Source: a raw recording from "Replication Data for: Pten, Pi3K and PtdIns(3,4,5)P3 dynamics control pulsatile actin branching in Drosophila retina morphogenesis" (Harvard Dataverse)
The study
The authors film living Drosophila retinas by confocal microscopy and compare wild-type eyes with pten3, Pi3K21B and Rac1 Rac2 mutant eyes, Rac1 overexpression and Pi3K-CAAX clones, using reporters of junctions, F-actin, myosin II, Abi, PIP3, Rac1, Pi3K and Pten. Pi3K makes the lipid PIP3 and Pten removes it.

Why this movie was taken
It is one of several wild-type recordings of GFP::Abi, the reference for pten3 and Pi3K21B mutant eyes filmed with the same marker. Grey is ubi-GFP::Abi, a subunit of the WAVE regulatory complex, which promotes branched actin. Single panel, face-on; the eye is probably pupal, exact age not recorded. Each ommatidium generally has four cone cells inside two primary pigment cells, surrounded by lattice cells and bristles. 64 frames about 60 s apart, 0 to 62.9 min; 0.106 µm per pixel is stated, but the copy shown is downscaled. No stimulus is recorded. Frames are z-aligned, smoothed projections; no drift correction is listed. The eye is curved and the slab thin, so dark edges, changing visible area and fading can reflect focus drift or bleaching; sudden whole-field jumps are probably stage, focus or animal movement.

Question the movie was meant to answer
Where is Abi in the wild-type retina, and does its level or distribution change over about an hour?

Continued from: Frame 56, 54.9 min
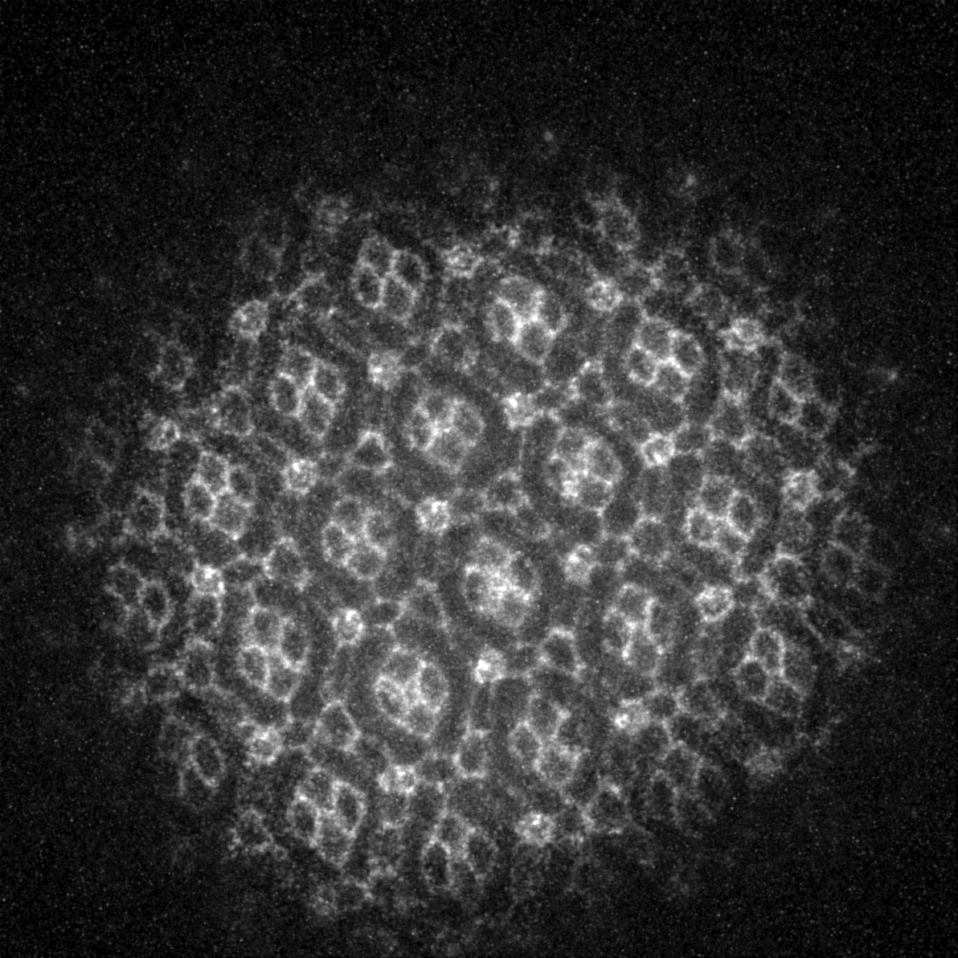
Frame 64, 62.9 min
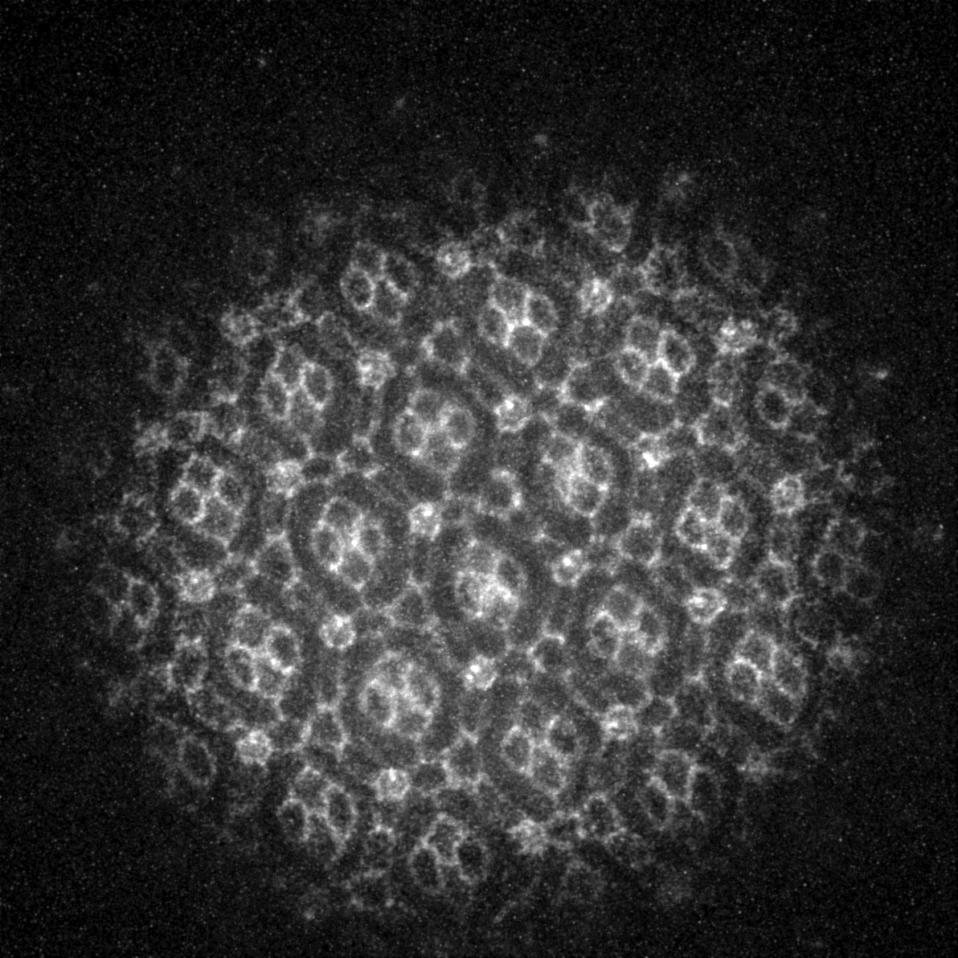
The retina ends the hour with its starting Abi distribution: cone cells and bristle groups rich, lattice contacts moderate, primary pigment cells low. Within that, cells still vary independently. The lattice corner cell that brightened at 54 min holds its arc of Abi to about 58 min and is back to its usual level by 61 to 63 min, so its second pulse lasts roughly five minutes, like its first. The compact cone-cell focus seen at 54 min is no longer distinct by 63 min. The central ommatidium is still dense at the end. In an ommatidium further out, Abi along the central cone contacts is high at about 59 to 61 min and drops at 62 min, but it is high again in the last frame.

The lattice pulses fit brief WAVE recruitment, probably renewing branched actin against contractile tension; the cone-cell changes are closer to ordinary scatter, and tilt could produce some of them. Abi does not report activity. Lattice cells show no clear neighbour exchange. Over the hour the visible area has shrunk by about 40% and one margin has almost disappeared, yet ommatidia that stayed near the top of the dome or moved toward it keep Abi within about 11% of their level at 4 to 7 min. The wild-type baseline is therefore a stable cell-type pattern with minute-scale local variation, and the wider fading is mainly a change in depth.

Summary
The wild-type retina holds a stable cell pattern while WAVE complex, reported by Abi, varies locally. In other work, Rac1 and PIP3 help activate WAVE, which drives Arp2/3 to build branched actin that can expand contacts against myosin tension. Cone cells and bristle groups are richest in Abi, lattice contacts moderate and primary pigment cells low, from 0 to 62.9 min. Cone clusters go from patchy Abi towards four outlined cells mainly in two one-minute steps, at 3 to 4 and 13 to 14 min, when the visible area drops by about 19% and 11%. These are probably focus steps to a slab nearer the apical junctions. Alongside them the eye rolls slowly: one margin fades through most of the hour, and whether a quartet looks outlined or patchy follows its distance from the top of the dome. The best candidates for WAVE recruitment are in the lattice, where contacts around corner cells brighten up to about 1.5-fold for a few minutes, as at 28 to 30, 37 to 41, 39 to 43, 48 to 52 and 54 to 59 min. Lattice cells show no clear neighbour exchange.

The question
The movie answers partly. Location is fairly clear: Abi outlines cone-cell and lattice contacts, concentrates in cone clusters and bristle groups, and is low in primary pigment cells; the 0, 31 and 62.9 min frames show the same ranking. Over time, no sustained redistribution between cell types appears. Ommatidia that stay near the top of the dome or move toward it keep their Abi within about 11% between 4 to 7 min and the end, while those that recede lose most of it, so the overall fading is mainly depth and roll, with little room for bleaching or a real loss; a change of less than about a tenth could be hidden. Locally, lattice contacts pulse over minutes, while most flicker at cone-cell contacts is no larger than ordinary scatter. Abi also does not report WAVE activity, and this movie alone cannot predict how the mutants differ.

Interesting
First, lattice corner cells gain Abi in pulses, and one does so twice, at 39 to 43 and 54 to 59 min. They sit at the corners without bristle groups, so they are probably tertiary pigment cells, which alternate with bristles around each ommatidium (PMC10690107). Brief flares of several minutes also occur on lattice contacts in another wild-type recording of this marker. Confidence is moderate that these are real recruitment; the repeat interval rests on one cell. Imaging with a junction marker, F-actin and myosin could test whether Abi pulses precede contact expansion.

Second, bristle groups keep strong Abi throughout, with bright spots in one at 11 to 12 min. They may maintain more branched actin, or simply have more membrane or reporter there. The enrichment is clear, its cause uncertain. A membrane marker, endogenously tagged Abi and bristle-specific Abi knockdown would help.

Third, many cone clusters show a dense central Abi patch instead of outlines. It is probably a pool at another depth of the same cells, below the junctions: patches sit near the top of the dome, where the slab cuts deepest, and give way to outlines as ommatidia move outward. Confidence in a depth effect is fairly high, but what the pool is remains unknown. One central cone contact that strengthens at 38 to 41 min may be real recruitment, with low confidence. Full-depth imaging with an apical marker, then Arp2/3 inhibition, could locate the pool and test its dependence on branched actin.

